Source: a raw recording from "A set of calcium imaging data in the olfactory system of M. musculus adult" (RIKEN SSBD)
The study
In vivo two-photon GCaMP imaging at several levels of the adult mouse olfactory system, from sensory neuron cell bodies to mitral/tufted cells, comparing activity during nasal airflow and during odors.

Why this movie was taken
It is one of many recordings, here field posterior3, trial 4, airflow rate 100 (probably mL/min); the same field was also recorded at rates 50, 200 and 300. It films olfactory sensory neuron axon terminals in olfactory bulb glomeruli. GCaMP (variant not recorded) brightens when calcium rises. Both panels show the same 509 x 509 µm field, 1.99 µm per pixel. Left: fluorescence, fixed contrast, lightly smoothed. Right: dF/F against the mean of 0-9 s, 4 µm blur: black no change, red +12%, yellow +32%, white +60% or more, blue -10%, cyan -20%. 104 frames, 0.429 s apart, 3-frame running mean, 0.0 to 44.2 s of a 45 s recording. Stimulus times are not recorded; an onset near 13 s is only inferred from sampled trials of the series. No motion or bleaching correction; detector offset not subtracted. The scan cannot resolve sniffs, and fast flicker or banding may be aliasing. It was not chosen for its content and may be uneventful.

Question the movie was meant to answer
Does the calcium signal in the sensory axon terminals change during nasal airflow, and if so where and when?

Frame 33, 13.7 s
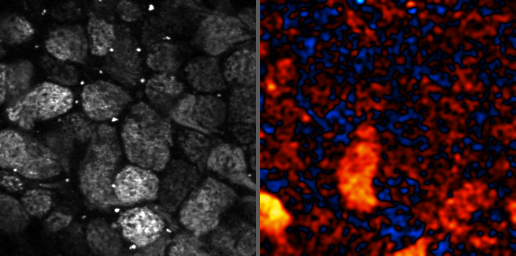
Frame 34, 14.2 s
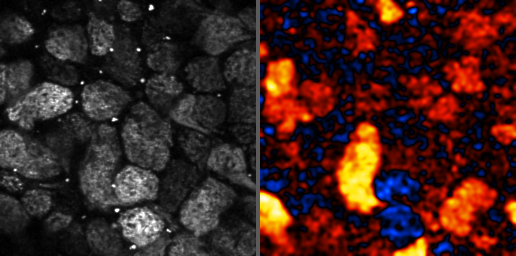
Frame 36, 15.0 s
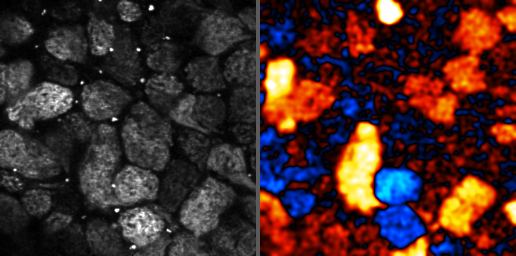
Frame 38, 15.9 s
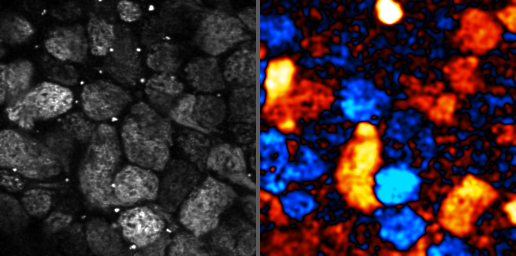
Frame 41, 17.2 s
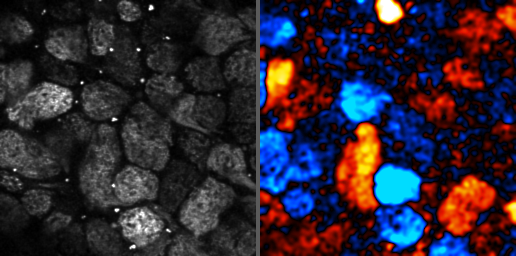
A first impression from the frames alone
One glomerulus outline contains compartments with different time courses. Frames: it fills fairly evenly by 15.0 s, then the outer flank fades first (17.2-17.6 s) while the upper and inner core stay stronger. By 24.9 s the flank is nearly empty. It refills at 27.0-28.8 s, after the presumed offset, and fades again from 30.0 s. A narrow weaker waist separates the small cap at the upper end, most clearly at 13.7 and 24.9 s. Knowledge: same-receptor axons branch within a glomerulus and are usually read as one input channel. Inference: this could be abutting glomeruli with similar tuning, subsets of axons with different timing (for example from different parts of the nose), or local presynaptic inhibition. Dimming and refilling of the flank, timed to flow, is hard to get from monotonic bleaching.

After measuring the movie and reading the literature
One glomerulus outline holds two airflow response types
Inside what looks like one ball of smell-nerve endings, the upper and lower parts light up together when air flows through the nose, but at one flow rate the upper part stays lit while the lower fades quickly, in all four repeats from one imaged field; it may simply be two touching balls.

The tests that would settle the cause, a z-stack, receptor-labelled axons and drugs, cannot be run here, and the source paper could not be read. What follows is seen in one outline of one field.

When air begins to flow near 13 s, an elongated dim glomerulus brightens as a whole, then its parts separate. In 4 of 4 trials at rate 100 the upper part, including the small cap, holds 0.53-0.66 of its peak until about 24 s and then drops; the lower part keeps only 0.28-0.35. A dividing line chosen on three trials predicts the fourth every time (0.23-0.29), and pixel maps correlate at 0.78-0.91.

The first reader was right that the outline holds different time courses, but two details change. The main division is upper versus lower; inner versus outer is secondary. The border is sharp on the inner side and graded on the outer. The refill of the flank is not reproducible at rate 100, 0 of 4 clearly; a rebound is plain only at rate 300, 1 of 1.

Processing is an unlikely source. Unregistered frames, strong erosion of the outline and background subtraction all leave the ratios the same, clipping is negligible, and a three-frame mean cannot make a difference lasting five to ten seconds. It does blur onsets, so small onset differences are not interpreted. One optical section may mix depths, which could produce the outer gradient.

My best reading is two abutting axon populations in one apparent outline, about 60%. The same test divides 4 of 6 outlines and finds nothing in 2, so merging of neighbours is common here and this case is not special. Several measurements count against a simple two-glomeruli picture: no dark gap follows the border, resting brightness does not step where the response does, the cap parts from the upper core at rate 300, and spontaneous signals do not separate the halves.

The difference also depends on flow: about 0.25-0.3 at rate 100, 0.05-0.07 at 200 and none at 300. The rate-200 plane is shifted and its map still resembles rate 100; the rate-300 plane matches. One movie each cannot establish a rule. Two receptors, or same-receptor axons of different sensitivity, would both give this.

The nearest work I opened, PMC6265328, shows contiguous compartments in mouse glomeruli, defined by odor and explained by receptor mixing. Xenopus glomeruli show sensitivity subgroups (PMC8270923). What remains new is only that here the compartments appear in airflow responses, as a difference in decay that weakens at higher flow.

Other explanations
1. Same-receptor axons differing in flow sensitivity or nasal origin: about 25%. For: half-rise within 0.06-0.17 s, difference depends on rate, no gap at the border. Against: spatial sorting of same-receptor axons by sensitivity is not established in mouse; two receptors predict the same data.
2. Local presynaptic inhibition of part of one glomerulus: about 8%. For: common onset then divergence. Untested; needs drugs.
3. Light from the suppressed neighbour or neuropil: about 3%. Against: background subtraction changes nothing; 8 px erosion changes nothing; at rate 300 local background falls most (-0.17) and the difference is gone.
4. Motion, focus, bleaching, scaling or averaging: about 4%. Against: unregistered frames give the same ratios; at most 0.003% zero and no saturated pixels in the outline; late/peak is insensitive to a fixed offset. The 3-frame mean cannot create a difference lasting 5-10 s, but it does make the small onset and time-to-peak differences uninterpretable. A single optical section can mix axons from neighbouring depths and may produce the outer gradient. Focus limits the rate-200 comparison: resting-image correlation in the outline 0.72, vs 0.95 at rate 300 and 0.97-0.98 at rate 100.

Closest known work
Nearest opened: PMC6265328 (passages). Same: contiguous functional compartments within one mouse glomerular outline, seen by two-photon imaging of sensory axons, attributed to mixed receptor innervation; 24.7% of active glomeruli in OMP-null, 4.8% in OMP+/- and 4.8% in OMP-GCaMP3 mice. Differs: there the compartments differ in odor tuning; here both respond to airflow and differ in decay at one rate. That airflow, time-course and rate dependence is all that is left as new.
PMC8270923 (opened, passages): Xenopus tadpole glomeruli typically show two axon subgroups differing in odor sensitivity, visible over part of the concentration range. Differs: species, odor, sensitivity rather than decay.
PMC12686850 (opened, passages): size and shape of mouse glomeruli; no function.
PMC13116878 (opened, passages): airflow and glomerulus-specific basal activity; passages read do not cover sub-glomerular differences.
PMC3027679 (not opened, search extract only): nasal flow rate reshapes bulbar odor response in rat.
PMC6175855 (opened, search words gave no match; abstract extract only): signals of one receptor-defined glomerulus.

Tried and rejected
Brightness step as support for two glomeruli: withdrawn after fixed-strip measurement; the row averages in a check mixed columns. Reversal at rate 300: rejected; differences are only -0.02 to -0.05 and the pixel-map correlation with rate 100 is -0.07 to -0.27, depending on trial and background. Complete loss at rate 200: also not right; its map still correlates 0.45-0.62 with the rate-100 maps, so the pattern is weakened. Flank refill at rate 100: rejected. Outer flank vs inner side as the main division: replaced by upper vs lower. Spontaneous covariance: near zero within and across halves at rest, no decision. Rate-300 rebound vs rate-100 map: rho -0.43, p 0.03 over 25 non-independent tiles in one movie, cap does not follow, only suggestive. Not run: rate 50 and the second rate-300 movie (limit of five reached), z-stack, receptor label, drugs.

